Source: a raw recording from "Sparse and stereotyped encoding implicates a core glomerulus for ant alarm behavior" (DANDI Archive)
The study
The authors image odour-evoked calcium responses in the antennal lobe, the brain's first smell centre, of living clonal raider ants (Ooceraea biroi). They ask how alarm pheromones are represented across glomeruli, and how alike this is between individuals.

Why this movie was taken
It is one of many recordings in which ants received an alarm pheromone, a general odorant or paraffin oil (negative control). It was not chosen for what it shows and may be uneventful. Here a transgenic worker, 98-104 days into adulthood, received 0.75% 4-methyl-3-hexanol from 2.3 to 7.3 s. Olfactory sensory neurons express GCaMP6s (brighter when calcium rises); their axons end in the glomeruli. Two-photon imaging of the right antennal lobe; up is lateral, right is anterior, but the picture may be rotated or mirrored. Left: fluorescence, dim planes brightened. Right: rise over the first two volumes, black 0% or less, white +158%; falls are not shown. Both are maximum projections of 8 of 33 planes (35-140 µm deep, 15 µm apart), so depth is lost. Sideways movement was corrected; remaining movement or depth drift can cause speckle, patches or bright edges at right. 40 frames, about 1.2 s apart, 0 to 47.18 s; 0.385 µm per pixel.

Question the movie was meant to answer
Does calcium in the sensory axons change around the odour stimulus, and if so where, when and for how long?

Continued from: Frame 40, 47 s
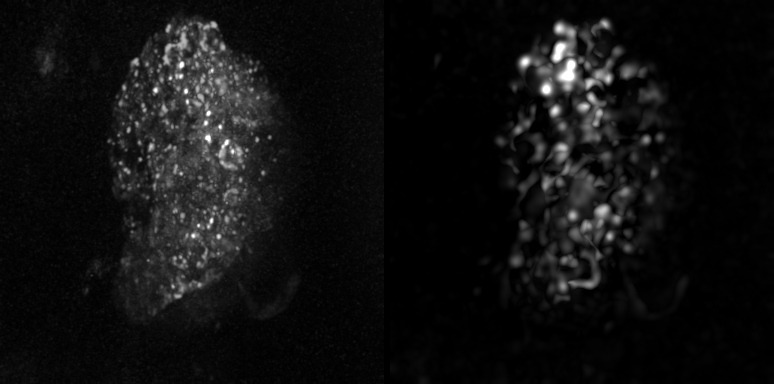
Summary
In this ant's antennal lobe, olfactory sensory axons carry odour input from the antenna to glomeruli, and GCaMP6s reports calcium in their terminals. At 0 s no glomerulus stood out as active. From about 2 s patchy rises appeared as the lobe's texture changed. From 8 s a small elongated structure just lateral to the ringed glomerulus, probably axon terminals, brightened; it peaked near 80% at 10 s, halved by about 16 s and was at rest by 23 s. A lateral group of probable axon swellings rose and fell repeatedly, at 2, 5, 7 to 8, 13, 16 to 22, 24 to 25, 31 and 36 to 47 s, mostly without odour and often more strongly. A medial spot rose from 5 s, peaked at 8 s and declined slowly and unevenly; a separate point beside it came and went. The brain kept moving in depth, and the lateral group largely follows that movement.

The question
Probably yes, in one small place. The terminals beside the ringed glomerulus rise at 8 to 10 s in both raw fluorescence and the change map and clear by about 23 s. The same structure brightened at the same times in another trial of this odour in this ant, and clear responses in other recordings, including 48% of this pheromone, also begin at 7 to 8.5 s and halve between about 15 and 29 s. The several seconds from nominal onset are therefore probably delivery delay; an earlier study of this preparation reports a 3 s delay (PMC11265976). One compact site would also fit that study's finding that few of about 500 glomeruli respond to alarm pheromones. The lateral group is not convincing, because it starts early, flares without odour and tracks depth. The medial spot starts at 5 s, before the other responses, and showed no comparable rise in the second trial, so it stays unexplained. The baseline was taken at a somewhat different depth, so lasting rises need not mean calcium, and further weak responses could be hidden.

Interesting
First, the likely response is only a few micrometres wide, smaller than the ringed glomerulus beside it. It could be part of a glomerulus caught by widely spaced planes, or an axon branch entering one. I have moderate to high confidence that it is odour-locked, but none of these frames shows which receptor drives it. Paraffin-oil trials in this ant, a dose series and all 33 planes would test it.

Second, the lateral group flares repeatedly in the same places. Swellings moving in and out of the sampled planes explain most of this; spontaneous firing may add to it. Long odour-free recordings with a calcium-insensitive second fluorophore would separate them. The lobe was already moving before the odour, with no special step at onset, so the movement is not clearly a reaction to the alarm signal. Muscle contraction, gut pulsation or airflow could each cause it; filming the body would help.

Third, bright specks fill the lobe at rest. In an ant this old they could be axon swellings, indicator clumps or autofluorescent pigment; I cannot tell which. Comparing emission spectra, young and old workers, and ants without GCaMP6s, plus staining for axon and synaptic markers, would help.

